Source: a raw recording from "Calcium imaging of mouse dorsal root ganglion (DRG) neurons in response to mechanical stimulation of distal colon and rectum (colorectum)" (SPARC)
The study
The authors keep ganglia (T12 to S1) connected to the colorectum ex vivo in warm Krebs solution, stimulate the colorectum mechanically and chemically, and map which sensory neurons respond. The collection covers many mice, ganglia and stimuli; nobody chose this recording for its content, so it may be uneventful.

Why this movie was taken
It records the T12 ganglion of a male mouse (18 weeks, zymosan group) during mucosal shear, fluid flow along the colorectal lining (stimulus read from the file name). VGLUT2 sensory neurons express GCaMP6f, brighter when calcium rises; few serve the colon. Top: widefield fluorescence, reduced in size. Bottom: same field, aligned, each spot's rise over baseline relative to its surroundings (black none, white 4%), lightly smoothed in space and time. It hides field-wide changes; focus shifts, movement or debris can light it up, and rings or crescents during shifts are probably dust. 175 frames, one in 12 of 2100, 0 to about 35 s (timed from the mouse's other recordings), so brief events can be missed. Onset times and scale are not recorded.

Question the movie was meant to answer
Do any neurons in this ganglion change their calcium signal during the recording, which ones, and when?

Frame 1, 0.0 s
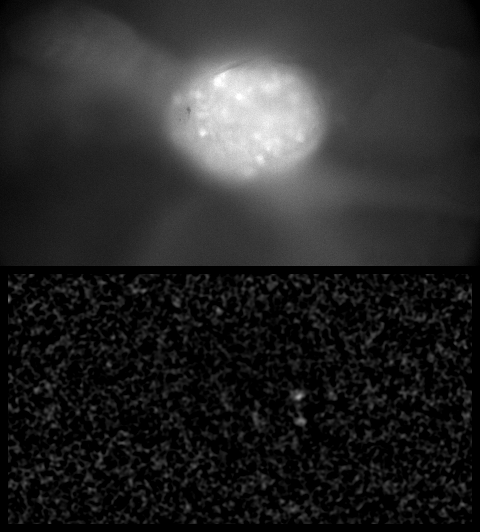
The T12 dorsal root ganglion holds the cell bodies of sensory neurons, packed into the bright oval mass, with fainter nerve or root trunks leaving at its two ends. Each neuron sends one axon branch to peripheral tissue and another toward the spinal cord; only a small minority at this level supply the colorectum. Fluid shear along the mucosa can deform endings in the lining, open mechanically gated channels and trigger spikes. When spikes reach the soma, voltage-gated calcium channels open and GCaMP6f brightens, then fades over roughly a second as calcium is cleared. The experiment asks which somata do this; zymosan, an inflammatory agent used to sensitise colorectal afferents, might change how many.

At the start most neurons appear quiet. The steadily bright somata probably differ in GCaMP6f level, resting calcium or depth, so brightness alone is not activity. Two neighbouring soma-sized spots toward one side of the ganglion already stand modestly above baseline, the one farther from the ganglion's edge being stronger. They may be two neurons with raised calcium, from ongoing firing or an event begun before recording. With stimulus onset unknown, they cannot be assigned to shear, and a small focus shift remains possible until their time course is seen.

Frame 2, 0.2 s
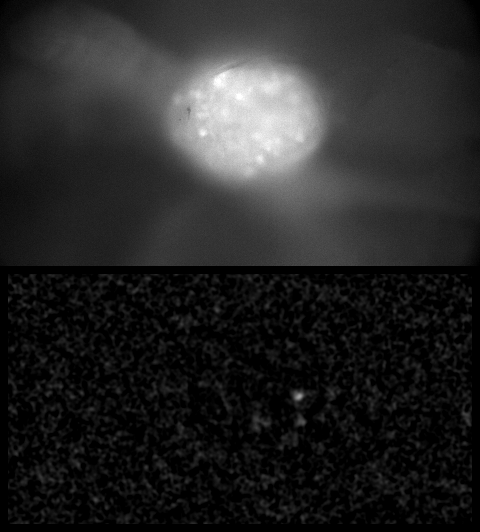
The same two neighbouring neurons stay above baseline, and no other soma clearly joins them. The stronger one holds its signal. The weaker one, nearer the ganglion's edge, looks slightly dimmer, but by no more than the flicker around it. A signal that stays in the same soma-sized places while the background grain changes is unlikely to be random noise, so raised calcium in these two cells remains the likelier reading, with a slight focus difference still possible.

Two tenths of a second is too short to separate continued firing from the slow tail of an earlier burst, because GCaMP6f and calcium clearance in a large soma both outlast the spikes, and the temporal smoothing adds to this. A faint patch among the bright somata beside the pair is too weak to call a response. The rest of the ganglion shows no local calcium rise, and nothing yet links the pair to shear.

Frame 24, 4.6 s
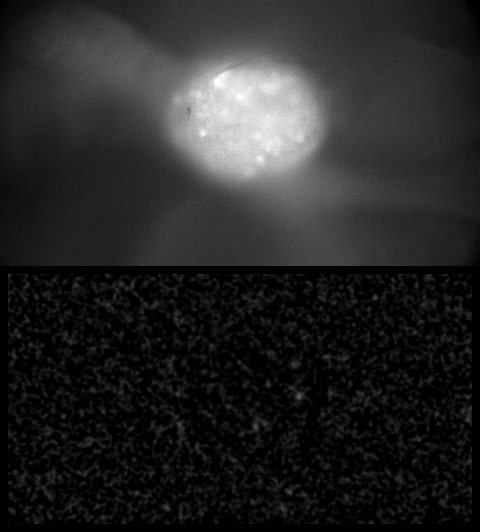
The two neighbouring neurons now show separate time courses, which suggests brief calcium events rather than sustained firing. The neuron nearer the ganglion's edge rises to about 3% above its surroundings by 1.0 s, weakens by 1.6 s and is close to background by 2.4 s. Its partner declines from 0.2 s, nearly disappears by 2.6 s, then returns at the same place by 3.2 s, is strongest near 3.8 s at about 2.5% and is fading now. Falls over about a second fit calcium clearance and GCaMP6f decay after short bursts of spikes, so the second neuron probably fired again.

Their opposite changes around 1.0 s argue against one shared brightness change. A steadily bright soma lying between them stays within about half a percent throughout, and the ganglion is not measurably displaced, so focus or movement is an unlikely cause. The faint patch among bright somata barely varies, unlike a transient, and no other neuron clearly joins. Repeated firing could be spontaneous or shear-driven; without stimulus timing, these signals cannot separate the two.

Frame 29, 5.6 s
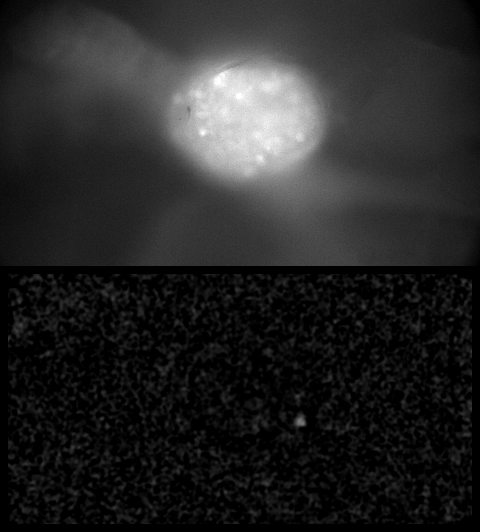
Calcium is rising in the pair's edge-side neuron as its partner recovers. A compact, soma-sized spot in that neuron's place emerges at 4.8 s, holds or dips slightly near 5.2 s, then climbs to its strongest at 5.6 s, about 3% above its surroundings. The partner fades towards the background by 5.2 s, fitting calcium clearance after its second event. Growth over several tenths of a second would suit a short train of spikes, each adding calcium before the last is cleared.

This is the second time the two have changed in opposite directions. A tilt or focus drift that favoured one soma and then the other should also alter the visible soma between them, but that cell barely changes, and the ganglion has not yet measurably moved. Independent firing is therefore the better explanation. The faint patch among bright somata also sinks into the grain after 5.0 s, so it is less steady than I noted. No other neuron clearly joins, and shear is still unproven as the cause.

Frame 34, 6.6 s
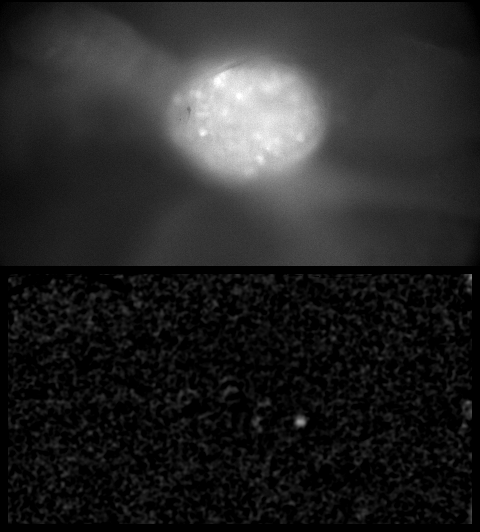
The pair's edge-side neuron keeps its calcium raised, probably because it is still firing. Its spot brightens a little from 5.6 to about 6.2 s, then holds to 6.6 s as a compact, rounded, soma-sized signal. After a single short burst, calcium clearance should already be dimming GCaMP6f, so a plateau suggests that entry keeps pace with clearance. This event has lasted nearly two seconds, longer than this cell's rise near 1.0 s. The partner stays near background, so the two are not sharing one sustained event.

Among the bright somata toward the middle of the ganglion, a weak, broken ring appears from 5.8 s, and a faint arc is visible nearby at 6.6 s. Their open outlines, and signals at the field's margin, suggest slight tissue movement rather than newly active neurons. Movement could also alter the plateau's height, though the spot's steady place and filled shape favour calcium. Shear remains unproven as the cause.

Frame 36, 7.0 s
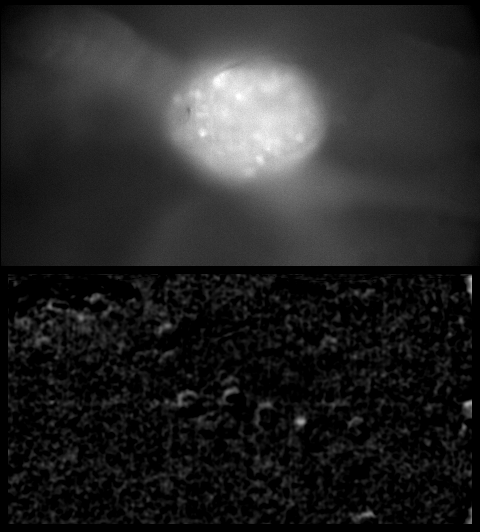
The preparation is moving, and this dominates the interval. Crescents grow together at several places in the ganglion from 6.6 to 7.0 s, all brighter on the same side, while patches appear over the nerve trunk and in tissue outside the ganglion, where no sensory somata are expected. The same crescents recur in place in other recordings of this ganglion, so they are tissue sliding past fixed dust, by about half a soma width at 7.0 s, and not neurons filling with calcium. In this ganglion's distension recordings the tissue shifts in four plateaus, the later ones larger, as pressure steps would pull it. A shift here therefore probably means that flow has begun to tug on the attached nerve, although a colorectal contraction could do the same.

The pair's edge-side neuron still stands out as a filled spot in the same place, perhaps slightly dimmer by 7.0 s. Its rise began about a second before the first measurable shift, which favours real activity and argues that flow did not start it. Its partner stays near background, and no other neuron convincingly joins.

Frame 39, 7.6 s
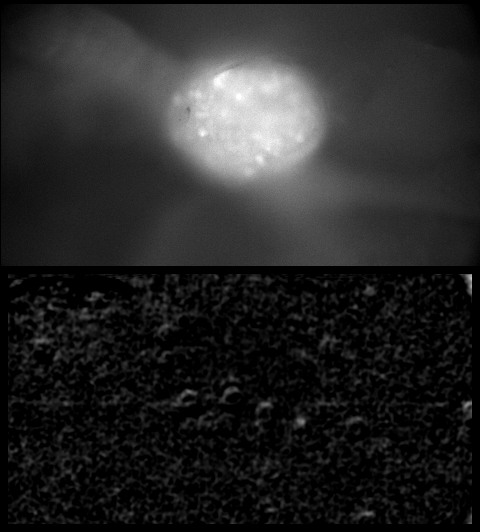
The tissue movement is easing. Crescents in the ganglion and patches over the nerve trunk stay strong at 7.2 s, then fade together by 7.6 s without vanishing. Separate neurons would not be expected to clear calcium in step with tissue that holds no somata, so this is the preparation settling back towards its earlier position, from about 7 px to 4 px of displacement, as the pull through the attached nerve slackens.

The pair's edge-side neuron holds its signal to 7.2 s, so the dip I suspected at 7.0 s was not the start of a fall; it then drops from about 3.6% to 2.3% above its surroundings by 7.6 s, still as a filled spot in the same place. Calcium clearance after firing slows would do this. The fall coincides with the easing movement, but the signal had stood nearly as high before the large shift, and nearby steady somata change by less than half a percent, so focus can explain little of it. The partner stays near background, and no other neuron convincingly joins.

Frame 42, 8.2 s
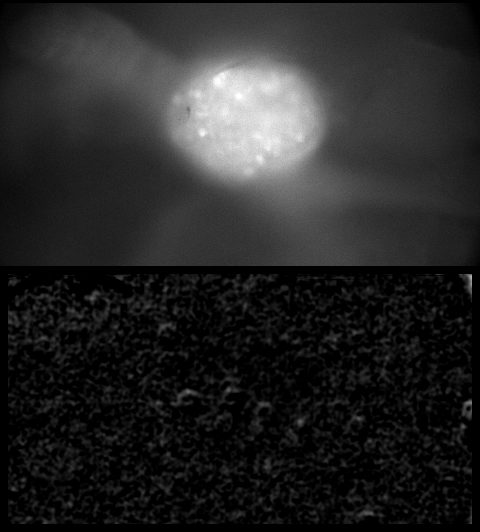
The pair's edge-side neuron is probably clearing its calcium. Its spot still stands out at 7.8 s and dims by 8.0 s; at 8.2 s it is small but still about half as strong as at 7.2 s. A fall to half in about a second fits pumps and exchangers removing calcium, and GCaMP6f releasing it, once firing slows or stops. The event has lasted more than three seconds since 4.8 s, longer than this cell's first, so a longer spike train is plausible. The partner remains near background.

The tissue has not fully settled. The crescents in the ganglion weaken to 8.0 s, but the one farthest from the pair sharpens slightly again by 8.2 s, and patches outside the ganglion flicker. The neuron follows its own decline while the tissue stays almost still from 7.8 to 8.2 s, which favours calcium clearance over movement. No other neuron shows a filled, soma-sized rise, and nothing yet ties this event to shear.

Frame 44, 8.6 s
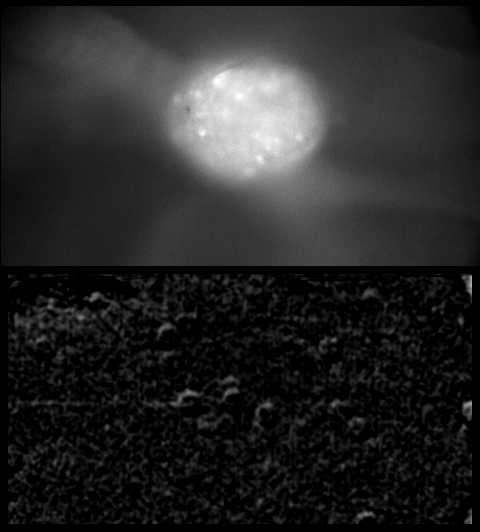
The preparation is shifting again, and no neuron shows a new calcium rise. Between 8.2 and 8.6 s the crescents in the ganglion and in tissue outside it strengthen together on the same side. A thin straight line also sharpens across tissue and ganglion alike, as a fixed camera pattern would once alignment follows moving tissue. The nerve trunk brightens in a diffuse patch over the same interval. Axons there could carry GCaMP6f, but this timing makes displacement or refocusing of the trunk more likely than a volley of spikes. Pulsing flow, or a contraction, could be pulling on the attached nerve, though the colorectum is out of view.

The pair's edge-side neuron persists as a faint spot at 8.4 s and loses its rounded outline by 8.6 s, when its fluorescence is still about 1% above its surroundings. Its calcium is therefore still falling rather than fully cleared, although movement makes so small a remainder uncertain. Its partner stays near background. Nothing yet links their events to shear.

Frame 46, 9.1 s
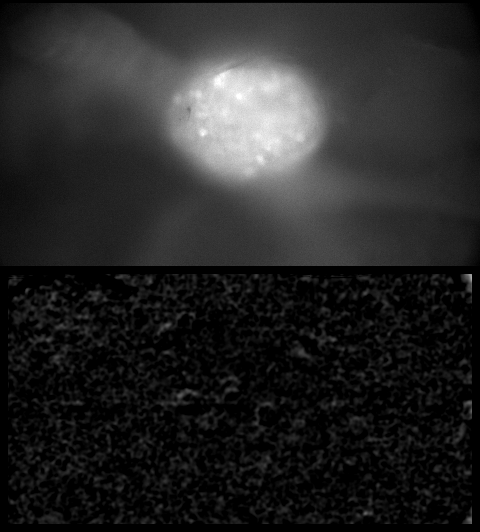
The preparation is swinging back towards its earlier position, and no neuron shows a convincing calcium rise. The crescents in the ganglion, the diffuse patch over the nerve trunk and the straight line all weaken slightly by 8.9 s and more clearly by 9.1 s. Because the trunk patch fades together with marks in tissue that holds no sensory somata, displacement remains a better explanation than a volley of spikes in its axons.

This is the second surge and retreat, with strong phases about 1.4 s apart. In other work, migrating contractions of the mouse colon last about a minute (PMC3625748), so pulses of flow are likelier than those to tug at this pace, though two swings do not establish a rhythm.

Neither neuron of the pair brightens again. The edge-side cell keeps a weak remainder, just under 1% above its surroundings, so its calcium is probably still returning to rest. A faint, elongated patch near the ganglion's margin appears only at 9.1 s, too weak and brief to call a response.

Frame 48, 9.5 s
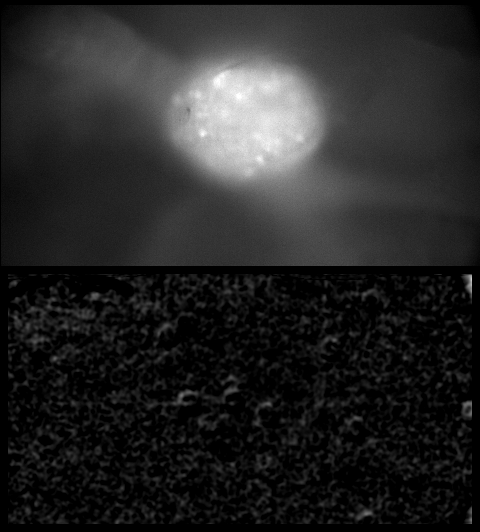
The preparation is moving again, and no neuron shows a convincing calcium rise. The crescents in the ganglion sharpen from 9.1 through 9.3 to 9.5 s, all on the same side as before, while similar arcs strengthen in tissue outside it and the nerve trunk brightens in a diffuse patch. Several bright somata soften as this happens, so the ganglion is probably also leaving focus. Displacement explains this shared change better than calcium entry into separate cells.

This third surge arrives about a second after the second, sooner than the first gap of 1.4 s, so the pull repeats without yet keeping a fixed beat. Pulsed flow would do this, and so could irregular tugging by the gut.

The faint, elongated patch near the ganglion's margin weakens by 9.3 s and is lost by 9.5 s, so it gives no evidence of a sustained response, and grain or movement could account for it. The pair's inner neuron stays near background, and the edge-side cell's last remainder sinks to within the noise, although defocus could hide a small rise.

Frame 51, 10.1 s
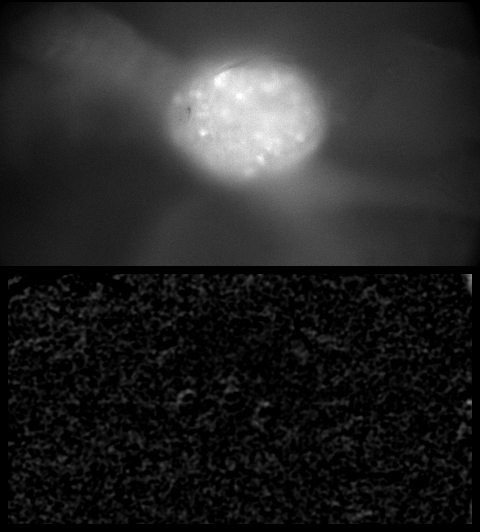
The preparation is relaxing from its third displacement, and no neuron shows a convincing calcium rise. The crescents in the ganglion stay strong to 9.7 s, then weaken through 9.9 to 10.1 s, and the diffuse patch over the nerve trunk sinks into the background with them. Arcs in tissue outside the ganglion fade over the same half second, so one mechanical recoil explains these losses better than calcium clearance in many separate cells. Faint crescents remain, and the tissue is still displaced by about 2 px, so it has not fully returned.

The strong phases fall near 7.2, 8.6 and 9.6 s, each a little weaker than the last. A source that pulls and slackens about once a second, such as pulsed flow, suits this better than one long contraction of the colorectum, although small irregular contractions could also tug the nerve.

Neither neuron of the pair clearly emerges as the movement eases, which fits calcium remaining near rest. A weak patch near the ganglion's margin at 10.1 s barely exceeds the grain and is not a response by itself.

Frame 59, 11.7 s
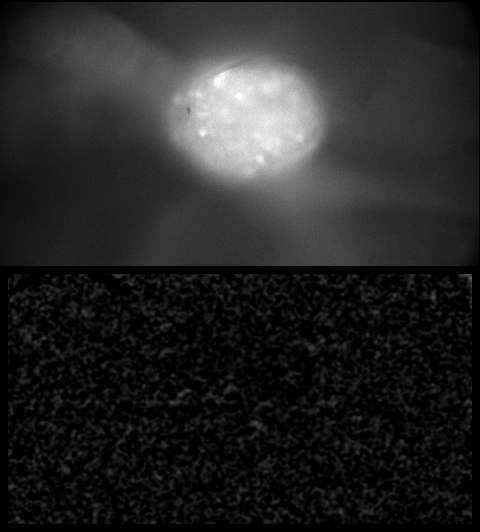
The ganglion is still being tugged, but the swings are dying away, and no neuron shows a convincing calcium rise. The crescents strengthen again from 10.1 to 10.3 s, stay clear at 10.7 s and weaken by 11.1 s. They return only faintly at 11.5 s and fade by 11.7 s. They keep their open outlines and rise and fall together, as expected if tissue slides past fixed dust, whereas calcium filling separate somata should give rounded spots.

The last strong phases fall near 8.6, 9.6, 10.5 and 11.5 s, so the spacing has settled at about 1 s. The other shear recording of this ganglion also holds one bout of swings, slightly less than a second apart, while its distension recordings show slow plateaus instead. Pulsed flow is therefore the likeliest source of the pull, and shear has probably been running since about 5.8 s.

Neither neuron of the pair reappears as the tissue settles, so their calcium is probably at rest. If this reading is right, shear evokes no detectable response here beyond the edge-side cell's event, which began before the movement.

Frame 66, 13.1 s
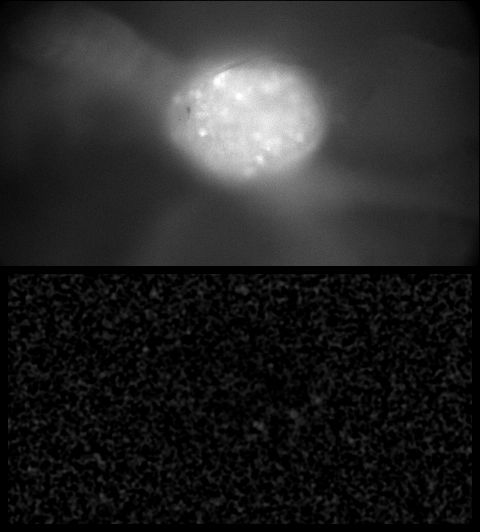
The ganglion has largely come to rest, and no neuron shows a clear calcium rise. The last crescents fade by about 12.1 s, and none return near 12.5 s, when a swing every second or so would predict one. The bout of pulling has lasted about seven seconds, close to the single bout in this ganglion's other shear recording, so flow has probably just stopped; a weaker pull could still lie below the grain.

With the movement gone, a faint patch over one bright soma stays in place from 11.7 to 13.1 s. It probably matches the patch noted earlier beside the pair. Its persistence argues against random noise, but it shows no rise and decay like a transient, so a slight focus offset on a bright cell is as likely as raised calcium.

At 13.1 s two weaker spots appear between this soma and the ganglion's nearby edge, close to where the pair lies. They may mark calcium entry restarting, but they barely exceed the flicker and need to grow or persist before counting as events.

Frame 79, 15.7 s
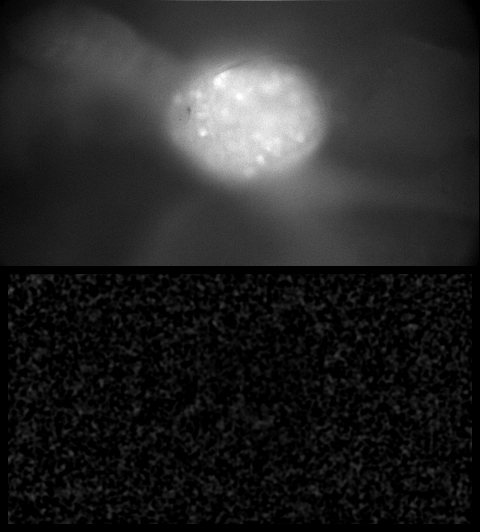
The pair's edge-side neuron probably has one small calcium event before the ganglion goes quiet. Of the two spots that appeared at 13.1 s, the one nearer the bright soma becomes, by 13.5 s, a patch on the same place as that cell's earlier events. Its fluorescence stays about 1% above its surroundings from 13.5 to 14.5 s and drops by 14.7 s. A short burst of spikes followed by calcium clearance would do this. It is only about a quarter as strong as the event near 6 s, but no other place sampled across the ganglion rises as much over that second. It comes after the tugging has stopped, so it may be spontaneous or a late effect of flow. The other spot, nearer the ganglion's edge, is gone by 13.5 s and does not count as an event. The inner neuron stays near background.

The patch over the bright soma dims by 14.9 s and is faintly suggested again at 15.7 s, so it is less steady than I described at 13.1 s. A weak arc nearby and slightly softer somata at 15.7 s suggest a small new focus shift. No other neuron shows a convincing rise.

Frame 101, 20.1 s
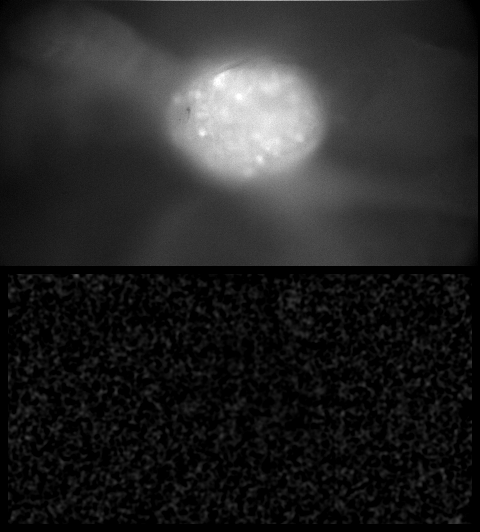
The ganglion stays quiet for more than four seconds, with calcium in its neurons apparently near rest. Neither neuron of the pair brightens again, so the edge-side cell's weak event was not the start of renewed firing. The patch over the nearby bright soma dims gradually without rising and falling, which suits slow focus drift better than spikes. A faint spot inside the ganglion at 16.5 s is gone by 17.1 s and does not exceed the grain enough to count. Earlier events in the pair lasted one to three seconds, so similar ones should have shown; single spikes or very small calcium entries could still be missed.

By 19.3 s a weak, diffuse patch appears just beyond the ganglion's margin and remains at 20.1 s. No sensory somata are expected there, so a small movement, refocusing or drifting debris is likelier than neuronal activity. With no tugging of the tissue now, flow has probably stopped and this is simply rest.

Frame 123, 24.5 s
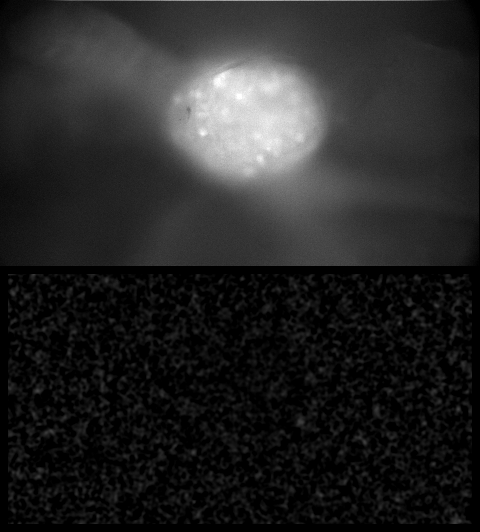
The pair's edge-side neuron probably has another brief calcium event at the end of this interval. A compact spot stands at this cell's place from 24.1 s. Its fluorescence jumps from about 0.3% at 23.9 s to 1.3% above its surroundings at 24.1 s and holds to 24.5 s. A few spikes adding calcium quickly would do this. It is weak, about a third as strong as the event near 6 s, but no other place sampled in the ganglion changes as much at this time. No swings of the tissue accompany it, so it is more likely spontaneous than driven by flow.

Until 23.9 s the ganglion stays quiet, and its neurons' calcium probably remains near rest. The inner neuron shows no sustained rise, and the grain inside the ganglion changes from frame to frame without building up in any other soma. The diffuse patch beyond the ganglion's margin weakens after about 22.3 s and is lost by 23.7 s. Its slow fading where no sensory somata are expected fits drifting debris or a small refocusing.

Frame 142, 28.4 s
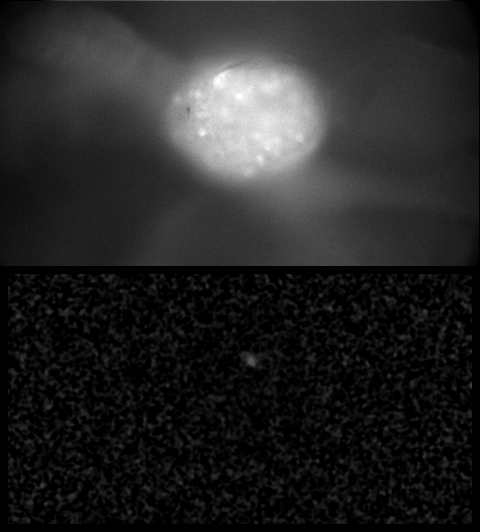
A third neuron, near the middle of the ganglion beside a steadily bright soma, is probably building up calcium. Nothing stands out there at 25.1 s. A faint spot appears abruptly by 25.7 s, stays near 0.7% above its surroundings to 27.2 s, then steps up by 27.6 s to about 1.4% and holds to 28.4 s as a soma-sized patch. This climb in two steps would suit repeated spikes adding calcium faster than the cell clears it; one short burst should already be fading. It lies more than six soma widths from the pair, so it is a different cell.

No crescents or patches over the nerve trunk accompany the rise, and the same place did not brighten when the tissue was tugged much harder earlier, which favours real activity. However, the tissue is drifting slightly, so slow refocusing next to a bright cell could contribute. A decline back to baseline would strengthen the calcium reading.

The pair's edge-side cell falls back sharply at 24.9 s, ending an event of less than a second. No other neuron joins. The swings that probably marked flow ended long before, so spontaneous firing is likelier than a response to shear.

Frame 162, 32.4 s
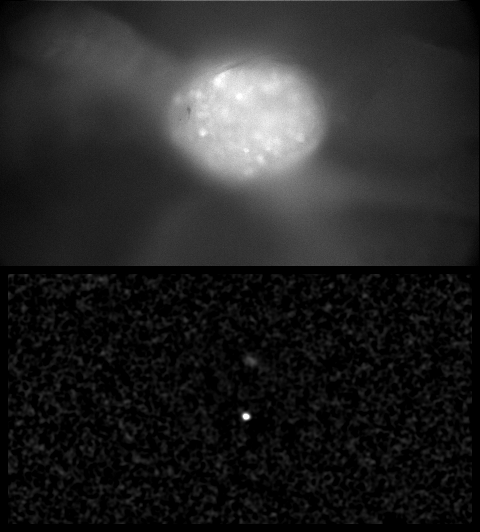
One small spot in the ganglion, between the middle and its margin, brightens sharply, making this the strongest change so far. It is absent at 31.0 s, faint by 31.8 s and at the display's ceiling by 32.4 s, when a new bright dot in the fluorescence itself is about 6% above its surroundings. Calcium entering a small-diameter neuron during a spike train could do this: the signal climbs over about a second in one fixed place, and no crescents suggest tugging. However, it is only about half as wide as the other active cells, so a bright particle is a serious alternative.

A dark body about two and a half soma widths across drifts over the ganglion from 30.2 s, dims the edge-side neuron near 31.2 s and leaves past the margin by 31.6 s. It is debris casting a shadow. It passes nearest the spot's place at 30.8 s, a full second before the spot appears, so it is not the spot itself, though it shows that material is loose in the bath.

The mid-ganglion neuron stays raised at about 1.4%; its apparent peak near 30.8 s may owe something to the passing shadow. That plateau could mean sustained firing, but slow refocusing remains possible. Both changes come long after the swings that probably marked flow, so neither is readily tied to shear.

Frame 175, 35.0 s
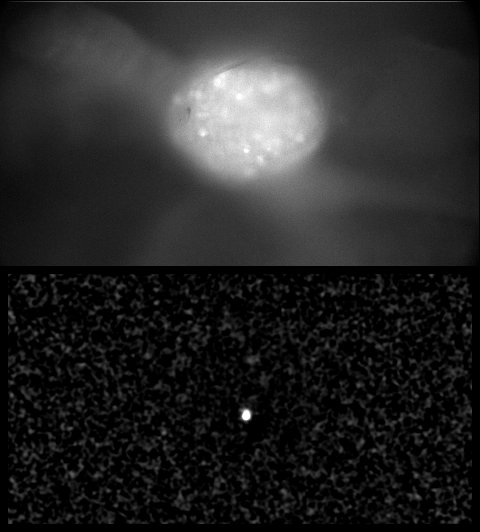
The small spot's signal has not returned to rest by the end of the recording, so its origin stays unsettled. Beneath the display's ceiling, its fluorescence rises to about 10% above its surroundings by 33.4 s, sags to about 7% at 34.4 s and recovers to 10% by 35.0 s. A small-diameter neuron whose firing slackens and resumes would do this. Another recording of this ganglion, focused at a different depth, shows a signal at nearly the same place that stays high and then fades over roughly ten seconds, which favours a cell with long-lasting calcium. A settled particle that moves or refocuses remains possible: the outline lengthens to one side after 34.2 s, and either recording could have caught the same particle.

The mid-ganglion neuron's patch looks fainter, but its fluorescence remains about 1.2% above its surroundings, close to its earlier plateau. It has therefore not clearly decayed; sustained firing or a lasting focus offset could hold it there.

Overall, the early pair are the likeliest active cells. No group of neurons responds together, and no event clearly begins during the swings that probably marked flow.

